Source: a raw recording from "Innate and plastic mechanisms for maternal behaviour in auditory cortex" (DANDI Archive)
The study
The authors imaged calcium in excitatory or inhibitory neurons of the auditory cortex of female mice while playing pure tones, pup distress calls, or calls morphed to be faster or slower. They ask how much of the cortex's sensitivity to pup calls is innate, and how experience with pups and oxytocin shape it.

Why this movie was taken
It is one of many recordings in the collection. NV108 (C57BL/6) is a pup-naive virgin female never co-housed with pups, a control for hearing calls under the microscope on three consecutive days; this is day 3. Calls with changed inter-syllable intervals were played; the file label includes 61f, listed among the prototypical calls. Sound times are not stored. Two-photon imaging in vivo, one grey panel: a calcium indicator (type not recorded) in excitatory neurons, brighter as calcium rises with firing. The clip covers 0 to 58.11 s, from raw frames 504-737 of 2020 at about 3.9 frames per second. A 7-frame running mean (1.8 s) and spatial smoothing blur brief events; flickering grain is photon noise. Contrast is fixed; motion and bleaching are uncorrected. No scale; the picture may be rotated or mirrored. Nobody chose the clip for its content, so it may be uneventful.

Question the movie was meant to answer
Do excitatory neurons in a naive female's auditory cortex change in brightness while calls of different tempo are played, and if so, which ones and when?

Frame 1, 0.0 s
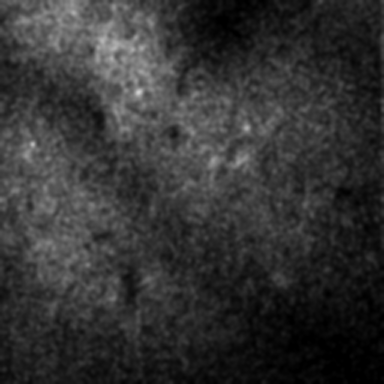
Excitatory neurons of the auditory cortex, mostly pyramidal cells, carry the calcium indicator here, within a mesh of their dendrites and axons (neuropil). Sound reaches them through the thalamus and other cortical cells. When a neuron spikes, voltage-gated channels admit calcium, which brightens the indicator and then clears over roughly a second or so. Unlabelled inhibitory neurons normally keep this firing brief and sparse, so a call may recruit only a few cells.

The experiment varies the gaps between pup-call syllables to ask which tempos these neurons follow. In other work, maternal experience and oxytocin strengthen and broaden such responses; this female has never lived with pups, so her circuit offers a baseline.

At this moment the tissue shows resting fluorescence, mostly diffuse neuropil glow. A few faint rings are probably cell bodies whose nuclei exclude the indicator. Broad dark bands are probably the shadows of overlying vessels, and the small round dark spots are vessels in cross-section or unlabelled cells. Several compact bright spots stand out, including one in the brightest neuropil and a small group nearer the middle of the field. They could be active cells or simply strongly labelled cells or processes; one frame cannot separate these, and no sound time is known.

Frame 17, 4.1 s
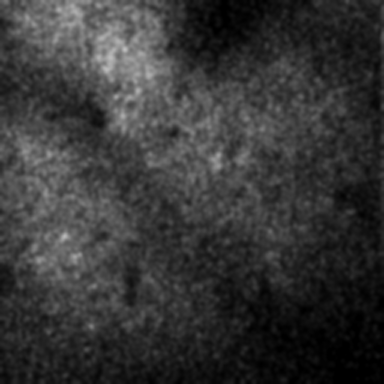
The excitatory network shows brief, scattered brightening while its overall glow climbs. Most compact spots last only about two seconds, close to the averaging window, so each could come from a much shorter calcium rise in a small process or cell. The one in the brightest neuropil weakens by about 1.5 s. Two near the middle peak around 1.3 s and are lost by about 2.8 s, while another at the border with the dark band peaks near 1.5 s and fades by about 3 s. Others appear later across the dark band.

The tissue pattern stays in register, so movement is not the obvious cause, although labelled processes slipping slightly in depth cannot be excluded. The small dark vessel or unlabelled cell near the middle looks fainter around 1 to 2 s, but photon noise alone can do that.

The surrounding neuropil gains about 6% over these four seconds. It pools many axons and dendrites, so this may be a slow rise in shared activity. Without sound times it cannot be called a response to a call.

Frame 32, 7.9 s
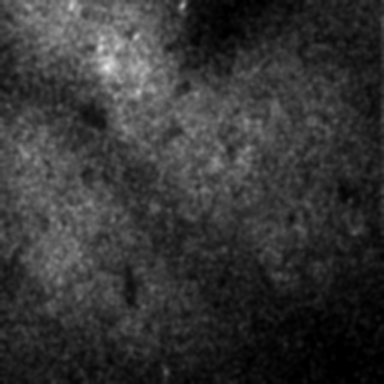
Small labelled structures brighten one after another, which fits sparse, local calcium rises in separate processes or cells. Across the dark band, a compact spot brightens to about 5.4 s and is gone by 7.2 s. In the brightest neuropil, another spot stands out from about 5.4 to 6.7 s, while a broader patch beside it strengthens from about 5 s and is still bright at 7.9 s.

The central pair of patches, probably cell bodies, show no change beyond their usual fluctuation around 5.4 s, and the brighter one dips near 7.7 s, so neither gives a sign of firing here. The tissue pattern keeps its place through the interval, and the small dark spots that seem to come and go do not vary more than noise. Refocusing therefore need not explain the spots, although a very small process could still slip out of a thin optical plane.

The neuropil holds its slightly raised glow until about 6.5 s and then sags by a few percent, so no new population response begins.

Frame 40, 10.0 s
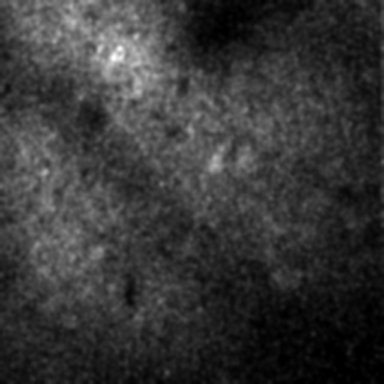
One of the central pair of putative pyramidal cells now gives the best candidate for a calcium rise so far. It strengthens from about 9.0 s and stays bright to 10.0 s, with a narrow extension that may be a dendrite or a second small structure. Its neighbour gains nothing measurable. If this is firing, input drove one cell and not the other, as expected where inhibition keeps activity sparse. The averaging turns even an abrupt onset into a ramp, so the true start is uncertain.

In the brightest neuropil, the patch prominent at 7.9 s gives way to a compact spot beside it, clear by 9.2 s and brightest at 9.7 to 10.0 s. The tissue pattern stays in register, so refocusing is a weak explanation for these rises.

The neuropil also brightens by about 4% from 8.7 to 10.0 s. The cell rises by far more than this, so it is not simply carried by the surrounding glow, but both may share an input. No link to a call can be made.

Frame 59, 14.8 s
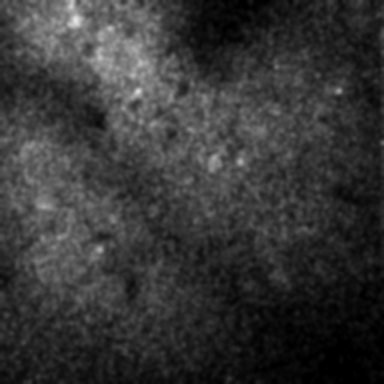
Small labelled structures keep brightening briefly at separate sites, which fits sparse firing in single neurites. The clearest is a compact spot where the brightest neuropil meets the dark band: it appears near 10.8 s, peaks around 12.3 s and is gone by about 14.1 s. It is much smaller than the putative cell bodies, so it is probably a dendrite or axon segment. Two more spots light up together, from about 10.2 to 12.0 s, on either side of the vessel-like dark spot at the neuropil margin. Their shared timing suggests two parts of one process, or two processes with a common input.

The central cell that brightened by 10.0 s fades gradually and loses its narrow extension, as calcium clearance would produce. Its neighbour shrinks from a broad patch to a compact spot by 14.8 s, which falling calcium alone would not explain and could include noise. The tissue pattern as a whole does not move.

The broad glow that rose by 10.0 s subsides within about one to two seconds. Several other spots stand out by 14.8 s without a second marked broad rise.

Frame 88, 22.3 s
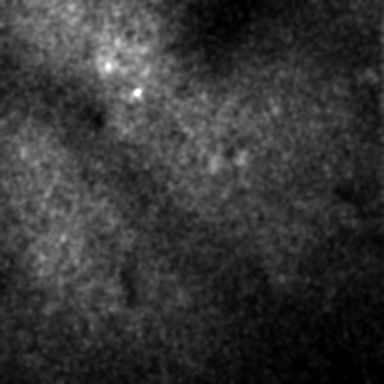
Two compact structures in the brightest neuropil brighten together between about 21.3 and 22.3 s, the strongest candidate calcium rise so far. The spot at the neuropil's lower edge had stayed faintly visible at the same site for most of the interval, so a structure already in view probably gained calcium. The other lies where a broader patch was bright around 17.4 to 18.4 s and had since dimmed. Their joint rise could reflect shared input to two small cells or processes, or two segments of one neuron. The tissue pattern shows no matching displacement, so bringing both into focus at once is the less likely reading.

Across the dark band, another spot is bright at 16.1 s, weaker at 17.4 s and gone by 18.4 s, as a brief calcium rise would be after averaging. The central pair persists without a clear rise.

The neuropil, if anything, dims by a few percent through this interval. The activity is therefore local and cannot be tied to a call.

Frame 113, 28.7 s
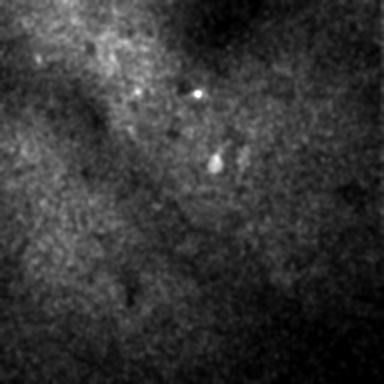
The brighter cell of the central pair now gives the strongest sign of firing by a whole neuron. Its body strengthens from about 27.2 s and by 28.7 s is a filled teardrop with a short taper. That shape fits a pyramidal cell and the base of its apical dendrite. Its neighbour gains nothing, so strong input or a burst of spikes probably reached one cell, as sparse coding predicts.

Earlier, the whole neuropil brightens by about 6 to 7%, from about 23.5 to 25.3 s, and then falls back below its starting level. After averaging, this could be an event well under a second long. Because neuropil pools many axons and dendrites, it may report a burst of shared activity, although its evenness across the field also allows a change in excitation light. The central pair does not join it.

In the brightest neuropil, the lower-edge spot peaks near 23 s and fades over some three seconds without vanishing, as calcium clearing would. At the neuropil margin, another spot, barely visible at 27.6 s, is intense at 28.7 s. No call can be assigned.

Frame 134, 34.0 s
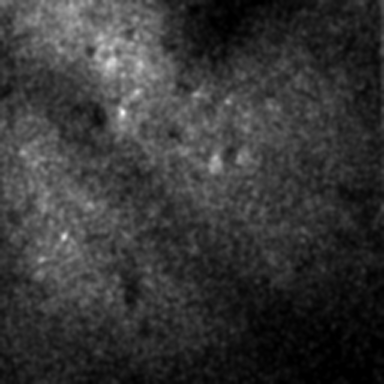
Calcium is probably clearing from the two structures that were strongest at 28.7 s. The central putative pyramidal cell dims mostly by about 31.2 s and then holds a weaker glow, its tapered extension lost. The intense compact spot at the margin of the brightest neuropil stays bright to 30.5 s and is only a faint streak by 33.3 s. It outlasts the averaging window and fades gradually while the tissue pattern stays in place, so falling calcium explains it better than refocusing.

A new spot at the border with the dark band emerges by 33.3 s and strengthens by 34.0 s, at the site that was bright near 1.5 s. Two others stand out across the band by 34.0 s, one of them where spots were bright near 5.4 and 23 s. Return at the same places suggests fixed neurites that are reactivated, perhaps by shared input.

The neuropil stays level for most of the interval and only begins to edge upward at its end, as these spots brighten.

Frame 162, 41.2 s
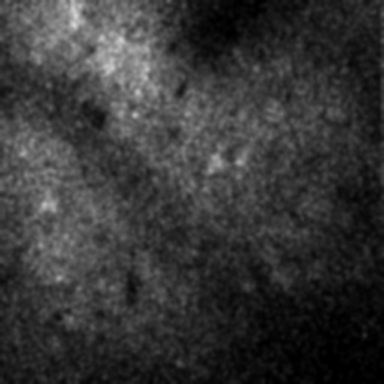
A modest shared rise now accompanies the local activity. The neuropil brightens by about 4% from 34.0 to 35.6 s and then falls below its starting level by 36.4 s. The border spot and the two across the dark band peak with its onset and are gone by about 35.3 s. Such coincidence suggests a common input reaching many fine axons and dendrites, which then clear their calcium together. The tissue pattern keeps its position, so a slip out of focus is less likely.

At about 36.4 s, the spot where the brightest neuropil meets the dark band brightens for some 1.5 s, at the place that was active near 12 s. At 39.9 s the border site brightens again, more weakly, and is mostly lost by 41.2 s. Across the band, an irregular patch absent at 38.9 s appears by 39.9 s and persists to 41.2 s. It is broader than the earlier spots, so it may be part of a cell body receiving input.

The central pair shows no convincing rise during the shared event. The lower-edge neuropil spot glows throughout, probably baseline labelling.

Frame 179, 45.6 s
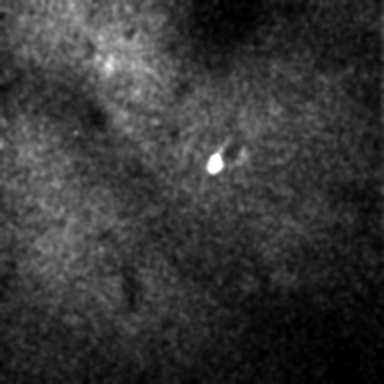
The brighter cell of the central pair now fires strongly, the clearest activity so far. Its body is only a dim, partly hollow outline at 44.8 s, as expected when the nucleus excludes the indicator, yet by 45.6 s it far outshines everything else and saturates the display. A burst of spikes probably opened its voltage-gated calcium channels faster than pumps and buffers could offset the influx. The averaging blurs the onset, so the true rise was probably sharper.

Refocusing cannot account for this: the dark spot beside the cell stays in view and its neighbour barely changes. The tapered process brightens too, supporting the earlier reading of a pyramidal cell with its apical dendrite, perhaps invaded by back-propagating spikes. A smaller rise around 42 to 43 s had faded first.

Across the dark band, the irregular patch is lost by about 42.8 s. The neuropil shows no broad rise, so strong firing is confined to one visible cell, and whether a call drove it is unknown.

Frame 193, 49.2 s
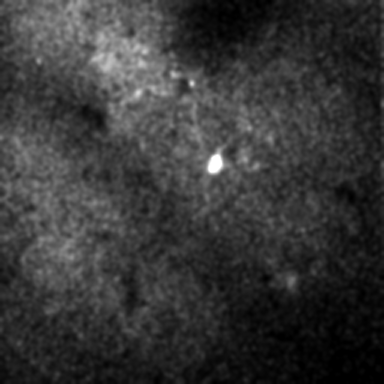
The central pyramidal cell holds very high calcium for the whole interval, probably because it keeps spiking after the first burst or took in so much calcium that clearance is slow. Its body stays saturated from 45.6 to 49.2 s, longer than the averaging alone would stretch one brief spike, but saturation hides any peak or early decay. The saturated body is largest near 46.6 s and has lost about a third of its area by 49.2 s, while its apical-dendrite-like process, clear to about 47.4 s, becomes shorter and fainter. The tissue pattern stays in place, so falling calcium is the better explanation, sooner in the thin dendrite because it has more membrane per volume.

The neighbour remains modest, so the strong drive is still not shared. Farther off, beyond the pair, a patch that had been faint brightens from about 46 s and persists, perhaps a second cell with modest calcium.

From about 48.4 s the neuropil begins a broad rise, about 5% by 49.2 s. Compact spots then appear around the vessel-like dark spot at the neuropil margin, at the two sites active near 11 s, with a faint thread running toward the active cell. Shared input could recruit all of these.

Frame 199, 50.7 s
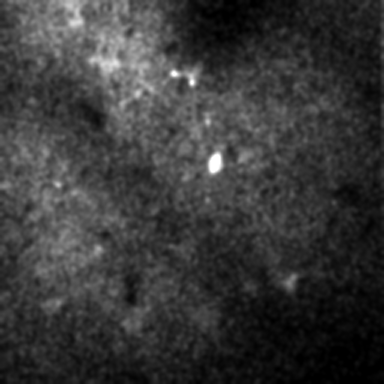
A broad rise in neuropil calcium probably sweeps this patch of cortex, the largest so far. The glow peaks near 50.2 s, about 10% above its level two seconds earlier, and most of the field takes part, unevenly. Unequal strength from place to place argues against a mere change in excitation light. In mouse visual cortex, neuropil signals are coherent over at least 200 µm and depend on brain state [PMC5519560], so shared input, arousal or movement could each produce such an event.

Fine neurites stand out with it. The thread between the neuropil margin and the active cell is clearest at 49.7 to 49.9 s, then breaks up. It could be a dendrite carrying the cell's activity, or a passing axon or dendrite; no junction with the body is resolved. Two compact spots by the margin strengthen to about 50.2 s and stay bright, perhaps active swellings or segments. The lower-edge neuropil spot now appears as part of a thin, kinked process, so it is probably not a separate small cell. Faint patches also brighten across the dark band.

The central pyramidal cell remains saturated but narrows further and its apical-dendrite-like process is hard to see by 50.7 s, so its calcium is probably falling slowly while the network around it becomes more active.

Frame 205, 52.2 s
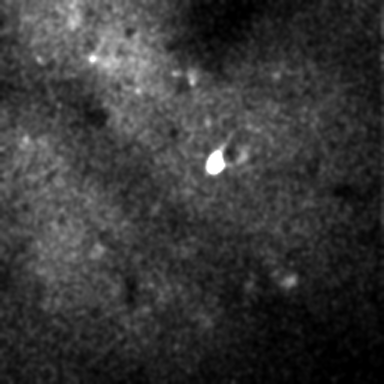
The central pyramidal cell probably receives a second surge of calcium some six seconds after its first. Its saturated body doubles in area from 50.7 to 52.2 s, and the ramp is about as long as the averaging, so the underlying change was probably abrupt. The apical-dendrite-like process returns, reaching well past the dark spot by 52.2 s, and the neighbour brightens slightly, the same combination as at the first rise. A renewed burst of spikes would refill body and dendrites in this way. However, the tissue begins to drift sideways here by a small fraction of the body's width, so the plane could also be passing back through the cell's wider middle. A short second process emerges from its flank toward the neighbour, perhaps a basal dendrite.

The broad neuropil rise fades from its peak, to within about 2% of its usual level by 52.2 s. The two neuropil-margin spots dim with it, one nearly lost, while the spot between them and the cell peaks near 51.5 to 51.7 s and fades. In the brightest neuropil, the compact spot that was active near 12 and 36 s grows again from 51.5 s, so the same neurite is probably reactivated.

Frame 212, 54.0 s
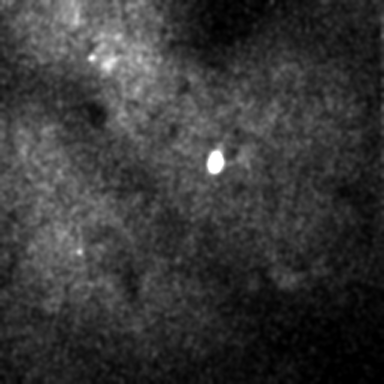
The central pyramidal cell keeps its calcium very high for more than eight seconds after its first rise, so repeated spiking is more likely than clearance after one brief burst, although saturation hides the actual level. Its saturated body is at its largest near 52.7 s and then shrinks from a teardrop to an oval, while its apical-dendrite-like process shortens to a stub. Calcium falling after the second surge would do this. The tissue is now also drifting sideways, by roughly a tenth of the body's width, so a changed plane may contribute.

The neighbour and the weaker patch far beyond the pair also fade, and both neuropil-margin spots are lost by about 53.5 s. Calcium clearing after the broad event near 50 s could end all of these together, and so could the drift.

In the brightest neuropil, the compact spot is brightest near 53.5 s and then dims, as a broader patch beside it strengthens from 53.2 s. Across the dark band, a pinpoint spot appears at 53.2 s and persists. Both could be local calcium rises or neurites moved into view. The neuropil as a whole stays only a few percent raised.

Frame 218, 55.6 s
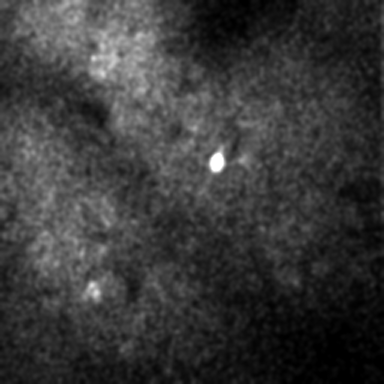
The neuropil brightens broadly again, as it did near 50 s. Its glow climbs by about 4% from 54.0 s to 55.6 s, strongest across the dark band and unevenly elsewhere, which fits a second wave of shared activity in many axons and dendrites. The tissue is also displaced most at this time, by roughly a tenth of a cell body's width, so movement may have accompanied or partly caused the change.

The central pyramidal cell still holds high calcium ten seconds after its first rise, but its load is probably clearing. Its saturated body shrinks steadily although the neuropil around it brightens, and its apical-dendrite-like process remains in view. The neighbouring dark spot becomes a slanted slit, so the displaced plane also alters the outline. The flank process reaches toward the neighbour most clearly from 54.3 to 54.8 s, then fades, supporting a basal dendrite passing through focus; no contact is resolved.

Across the dark band, the pinpoint spot is lost by about 55.0 s as a broader patch nearby appears at 54.3 s and strengthens steadily to 55.6 s. It borders a faint rounded profile, perhaps a cell body, so it could be a local calcium rise or a neurite moved into view. The two spots in the brightest neuropil dim.

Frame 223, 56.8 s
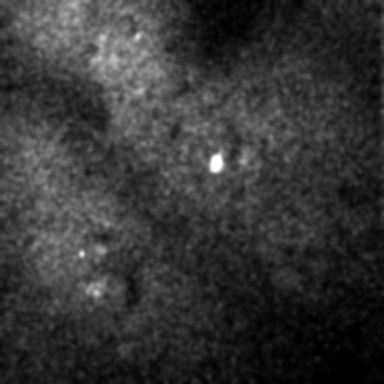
The second broad neuropil rise collapses within about a second, from nearly 7% above its usual level to slightly below it by 56.8 s. Calcium clearing from many neurites after a brief shared input would end this way. The tissue is also sliding back toward its earlier position, so part of the change may be movement.

The central pyramidal cell keeps high calcium eleven seconds after its first rise, though its saturated body narrows further and its apical-dendrite-like process fades to a short stub. This continues a decline that began near 52.7 s, while the drift first grew and then partly reversed, so clearance is a better explanation than displacement alone.

Across the dark band, the pinpoint spot seen near 54 s stands out again by 56.1 s and strengthens to 56.8 s, as a rounder patch beside it becomes clearer. The patch bordering the faint rounded profile dims from about 56.6 s. In the brightest neuropil, the spots at its edge fade while another grows farther inside from about 56.1 s. Brief calcium changes in separate neurites could produce this exchange, with the sliding tissue contributing. Sustained strong activity remains confined to one visible cell.

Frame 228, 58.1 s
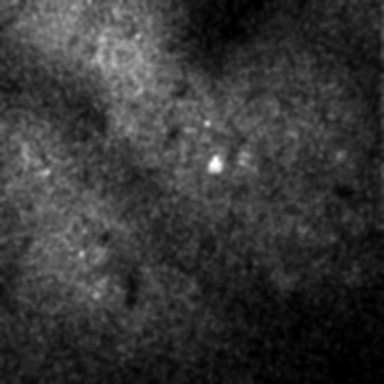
The central pyramidal cell is probably clearing calcium, more than twelve seconds after its first rise. Its saturated area falls by more than half between 56.8 and 57.9 s as the base and flanks drop out of saturation, leaving the brightest core toward the apical side by 58.1 s. The tissue has slid back close to its original position and the neighbour stays visible, so displacement or loss of focus cannot easily explain the fall. The dimmer base might be the nucleus, which holds less indicator.

Beyond the apical side, a pinpoint spot emerges at 57.9 s and is clear by 58.1 s, at the site that was bright near 51.7 s, so it is probably the same neurite gaining calcium or returning to focus. Across the dark band, the earlier pinpoint spot and nearby patches dim as others appear farther along.

The neuropil stays near its usual level after its two broad rises around 50 and 55.6 s. Strong, sustained activity is convincing in one cell only, and without sound times neither it nor the broad rises can be tied to any call or tempo.

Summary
Excitatory neurons turn sound-driven and ongoing input into spikes. Spikes admit calcium through voltage-gated channels, and pumps and buffers then clear it, while inhibition usually keeps firing sparse. For most of the movie this network showed small, scattered changes: compact spots, probably dendrite or axon segments, came and went, and several returned at the same sites, as reactivated neurites would. The tissue kept its position until about 50.7 s, then drifted by roughly a tenth of a cell body's width until about 57 s, so movement is a concern mainly there, although slight depth changes cannot be excluded.

One putative pyramidal cell stood apart. It strengthened modestly at 9.0–10.0 s, 27.2–28.7 s and 41.5–43.3 s, was dim again by 44.8 s, then saturated the display by 45.6 s, with a tapered process that is probably its apical dendrite. Its saturated body shrank to 50.7 s, doubled again by 52.7 s and had largely left saturation by 58.1 s. Two bursts, each followed by slow clearance, are likely, though the second coincides with the start of the drift.

The neuropil also rose broadly and briefly: by about 4% near 10 and 35 s, 6–7% near 24.5 s, 10% near 50 s and 4–5% to 55.6 s. Fine neurites lit up during the largest rise.

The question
The movie answers this partly. At least one excitatory neuron in this naive female changed strongly: the brighter cell of the central pair is dim at 0.0, 14.8 and 44.8 s, saturated at 45.6 and 52.2 s, and still bright but smaller at 58.1 s. Its rise at 44.8–45.6 s cannot be refocusing alone, because its neighbour barely changed and the tissue did not move. Its three earlier rises are good candidates. The broad neuropil rises are real changes in brightness, but may reflect shared input, arousal, movement or, for the most even one near 24.5 s, excitation light. Whether calls drove any of this, or which tempo, is not answered, since sound times are absent. This single clip also cannot show innate sensitivity or effects of experience, and weak responses could be lost in noise and averaging.

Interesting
1. The central cell held high calcium for over twelve seconds. This could mean repeated bursting, slow clearance, or an unhealthy or overfilled cell. I am confident of the duration, not the cause. In another recording of the same field that day, the same cell also saturated twice and returned to a similar resting level within seconds, so permanent overfilling is unlikely. Simultaneous cell-attached recording would separate firing from clearance.

2. The neighbour did not share the strong event. The two cells may receive different input, or inhibition may hold one back. In awake rat auditory cortex, a sound strongly drives fewer than 5% of neurons at any instant [PMC2214813], so such contrast is expected. I am fairly sure of the contrast, but unsure of its basis. A fainter patch beyond the pair did brighten from about 46 s, peak near 52.2 s and fade by 54.5 s. Repeated calls with known times, whole-cell recording and local silencing of inhibitory neurons would test this.

3. The broad neuropil rises did not simply follow the central cell, which fired strongly at 45 s before the rise near 50 s. They may show population input that most cell bodies here do not turn into strong firing. Swings of about 5–10% also occur in other recordings, including one with pure tones, so they need not be responses to calls and my confidence in their cause is low. Sound times, pupil and movement tracking, and a monitor of laser power would separate the explanations.

